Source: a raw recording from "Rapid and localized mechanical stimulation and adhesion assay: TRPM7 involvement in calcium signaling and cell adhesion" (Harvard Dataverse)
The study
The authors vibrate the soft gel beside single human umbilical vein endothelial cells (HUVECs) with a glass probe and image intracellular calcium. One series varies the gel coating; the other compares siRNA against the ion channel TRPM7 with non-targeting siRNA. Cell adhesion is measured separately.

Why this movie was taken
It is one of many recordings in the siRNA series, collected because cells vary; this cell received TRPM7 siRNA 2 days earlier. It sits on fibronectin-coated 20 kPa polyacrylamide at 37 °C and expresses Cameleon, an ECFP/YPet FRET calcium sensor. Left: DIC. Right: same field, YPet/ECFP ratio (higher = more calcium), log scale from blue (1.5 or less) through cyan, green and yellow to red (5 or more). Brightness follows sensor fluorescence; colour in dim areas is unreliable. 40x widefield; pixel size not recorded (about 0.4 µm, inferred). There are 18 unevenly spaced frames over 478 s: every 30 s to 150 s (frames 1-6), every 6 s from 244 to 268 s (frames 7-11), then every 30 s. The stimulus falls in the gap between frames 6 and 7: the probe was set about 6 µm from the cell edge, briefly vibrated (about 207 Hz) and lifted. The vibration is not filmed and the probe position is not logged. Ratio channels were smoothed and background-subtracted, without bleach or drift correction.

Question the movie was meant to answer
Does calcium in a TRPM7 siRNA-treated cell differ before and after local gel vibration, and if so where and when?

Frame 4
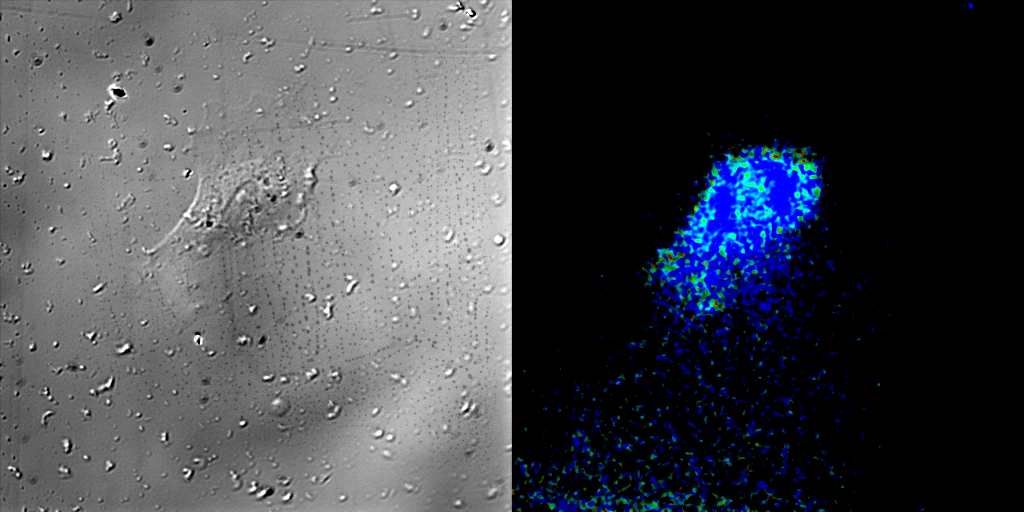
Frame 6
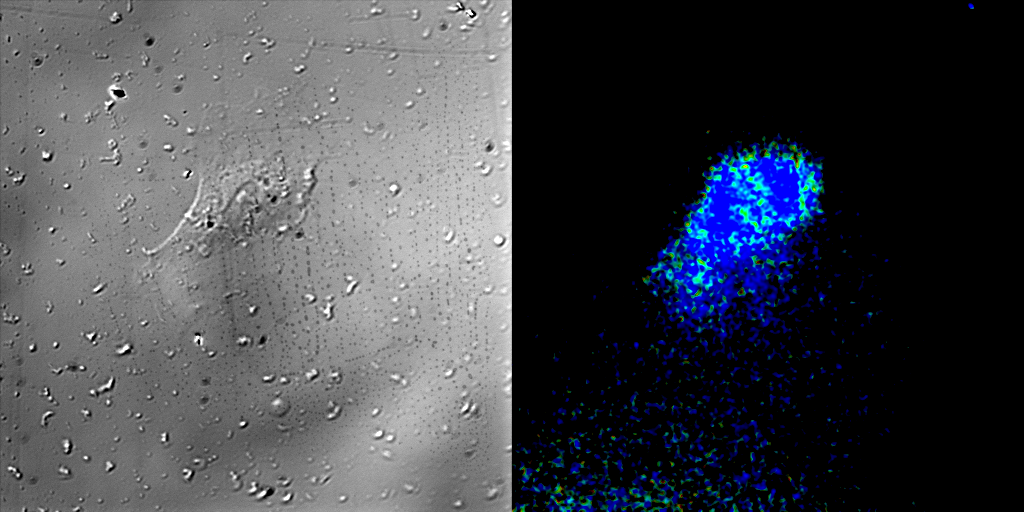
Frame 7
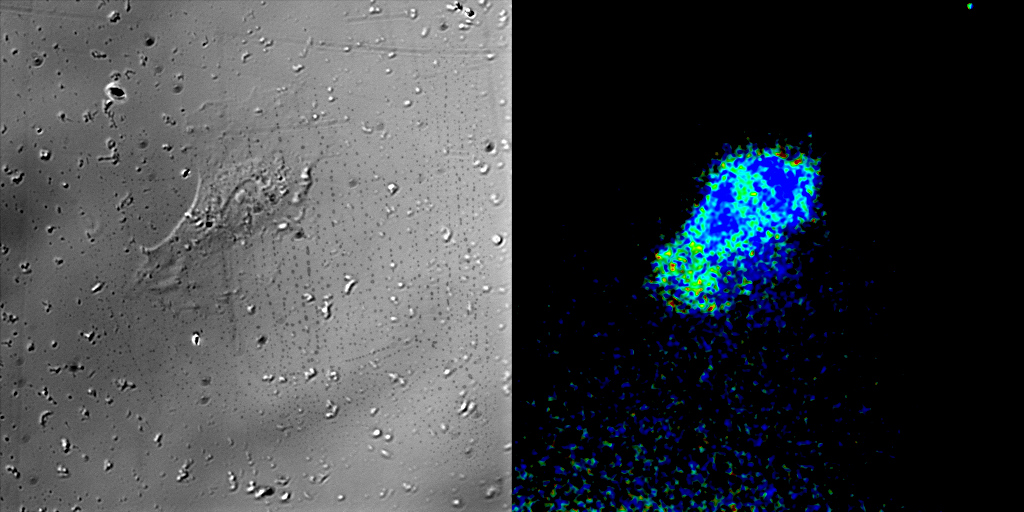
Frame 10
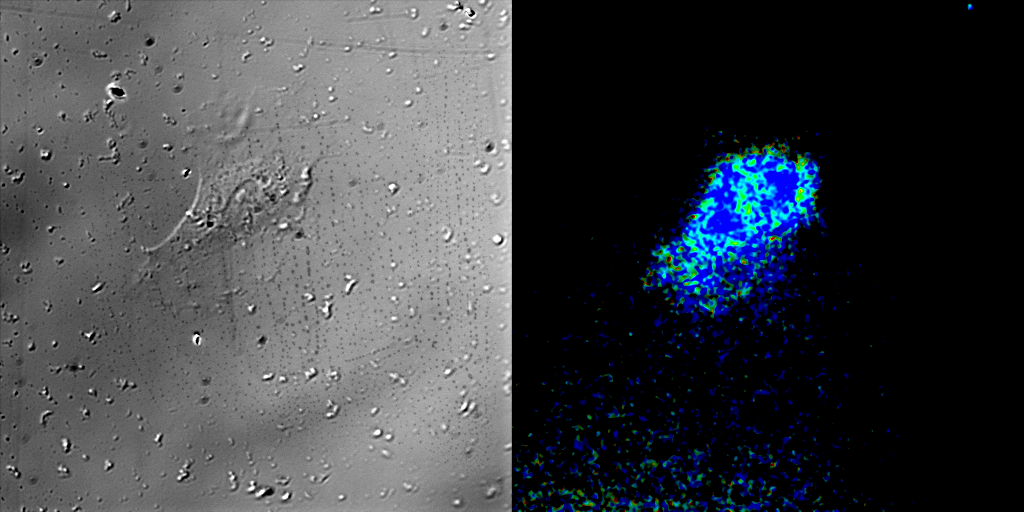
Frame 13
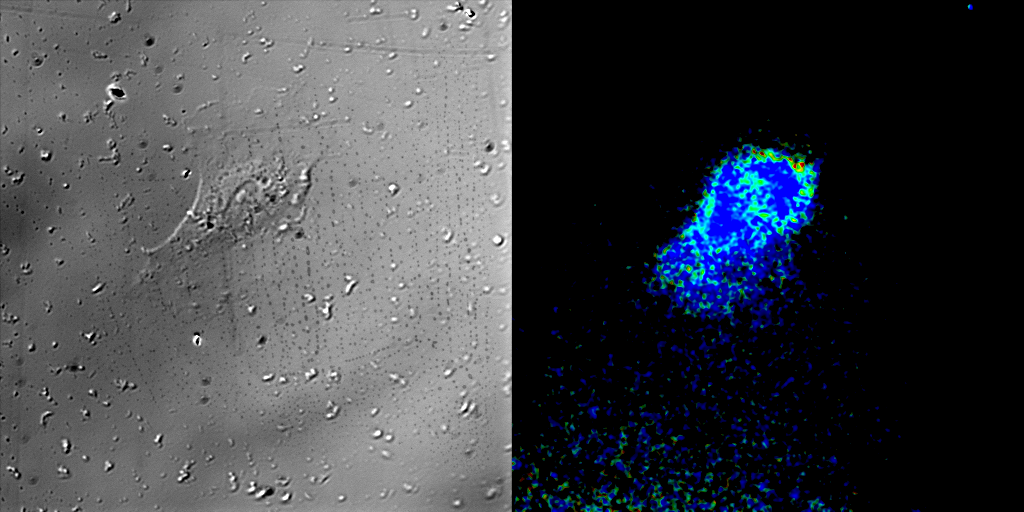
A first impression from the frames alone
Calcium is steeply graded from the lamella in the first frame after vibration and levels off within about 12 s. Seen: in frame 7 the lamella's ratio is clearly above its pre-stimulus level (about 20-25% by the notes), the body is up less and the far end hardly at all. By frame 9 lamella and body are about level. Known: buffered calcium diffuses slowly, and in an earlier HUVEC vibration study most untreated cells responded globally. Inference: calcium entered at the stimulated end with too little IP3-driven ER release to make a regenerative wave. Weak entry, TRPM7 loss or ordinary variation could each cause this. A gradient still present in frame 7 suggests that entry was recent or still continuing, unless the vibration came only shortly before that frame; the stimulus time is not known.

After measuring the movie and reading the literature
Calcium rises near the probe, then evens out
In this one cell calcium was highest at one end in the first image after the gel beside it was vibrated and was even again 12 seconds later; cells without the gene knockdown also showed an uneven start, and the source paper already describes a response strongest near the probe.

What cannot be tested comes first: the raw donor and acceptor signals, the stimulus time, the probe position and the 94 s before frame 7 are missing. A cell-wide rise in that gap is therefore not excluded, and no mechanism is tested here.

When the gel beside an endothelial cell is shaken, calcium can rise at the near end only or throughout the cell. In this cell the first frame after vibration shows a steep gradient: 35-39% up at the tip, 3-8% at the far end. By thirds, near, middle and far are +19.8, 7.0 and 4.3%, then +12.8, 7.6 and 9.5% six seconds later, then about 7% everywhere at 12 s (these values are compressed by the colour scale). With direction left free, the gradient is 0.125, 0.085 and 0.013 against a baseline maximum of 0.063. It has gone by 12 s. Edge erosion, image shifts and a clipping simulation do not produce it, and equally dim lamella on the other side does not change. Lamella brightness rose too, so a small focus or thickness contribution remains possible.

An uneven start toward the lower side appears in 5 of 7 stimuli, including 2 of 2 non-targeting cells. Levelling within 12 s is seen in only 2 of those 5. In the clearest non-targeting cell a compact tip spot fades while the body fills in, and the cell is level at 36 s. One TRPM7 cell took about 52 s; another kept a weak gradient past 89 s. Against the pattern, D2C2 gave no lower-side excess the first time it was stimulated, and D1C3 is ambiguous because it is clipped.

The best reading, at about 70%, is a rise that began at the probe-side end and then spread and cleared. The probe side is inferred. The membrane route and the role of the ER come from drug experiments in the 2011 study, not from this movie. Weak amplification fits, since the mean rise does not grow here while it doubles in one non-targeting cell; but it also grows in TRPM7 cell D2C6, so no TRPM7 link follows. TRPM7 loss is not needed for a gradient.

The source paper already says most responses are a transient rise near the probe tip, weaker farther away, and the 2011 paper plots near, middle and far time courses. Only this cell's levelling time is left. By the 2011 local/global rule the cell is local in frame 7, global in frame 8 and borderline by peaks (0.48), so sampling time may matter to that label.

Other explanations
1) Cell-wide rise during the unfilmed gap, with the thin lamella rising more or clearing differently (about 18%). For: the hot patch is thin lamella; the gap is 94 s. Against: the far third is still rising at frame 8; the equally dim right skirt rose only 0.004; the control cell's spot is compact within surrounding thin lamella. Not excluded without faster imaging.
2) Focus, thickness or overlying debris in the lamella (about 9%). For: brightness rose 14-20% and a DIC object lies there. Against: a similar object is non-fluorescent; the control hot spot also brightens (0.603 to 0.67) as its ratio rises.
3) Clipping, edge shift, dim-area or background artefact (about 3%). Against: erosion, shift, simulation and dim-pixel controls.
4) TRPM7 loss as the necessary cause: contradicted by 2 of 2 non-targeting cells; a partial contribution is untested.

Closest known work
PMC4422584 (opened; source). Same: rise near the probe, weaker farther away, same cells and stimulus. Differs: no levelling time found.
PMC3203865 (2011, passages opened), the nearest earlier paper. Same: HUVEC, Cameleon, gel vibration, closer/middle/farther time courses, local (20%) versus global (80%) responses. EGTA abolished most responses; Gd3+, thapsigargin, U73122 and ML-7 gave mostly local ones. Differs: lateral vibration, no TRPM7 siRNA. By its rule (far rise at least half of near) this cell is local at frame 7 (0.21), global at frame 8 (0.74) and borderline local by peaks (0.48; 0.45 after erosion), on clipped values.
PMC8429465 and PMC4642269: search openings only; TRPM7 calcium entry by FRET, and TRPM7 under shear. Neither opening describes a subcellular gradient after local vibration.
Left as new: only the levelling time in this cell.

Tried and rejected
Plain hue medians: the body is clipped at 1.5; replaced by a censored fit and tile means. Bootstrap intervals as the significance test: too narrow, since they also reject zero in four baseline frames. Separating YPet from ECFP through brightness: the file does not say which signal sets brightness. Dating the stimulus from the gradient: durations vary too much. Locating the probe from DIC differences: only suggestive. Diffusion fit: not attempted, with an inferred pixel size and two useful time points. A first run of the direction-free test stopped on empty tiles and was repeated without them.

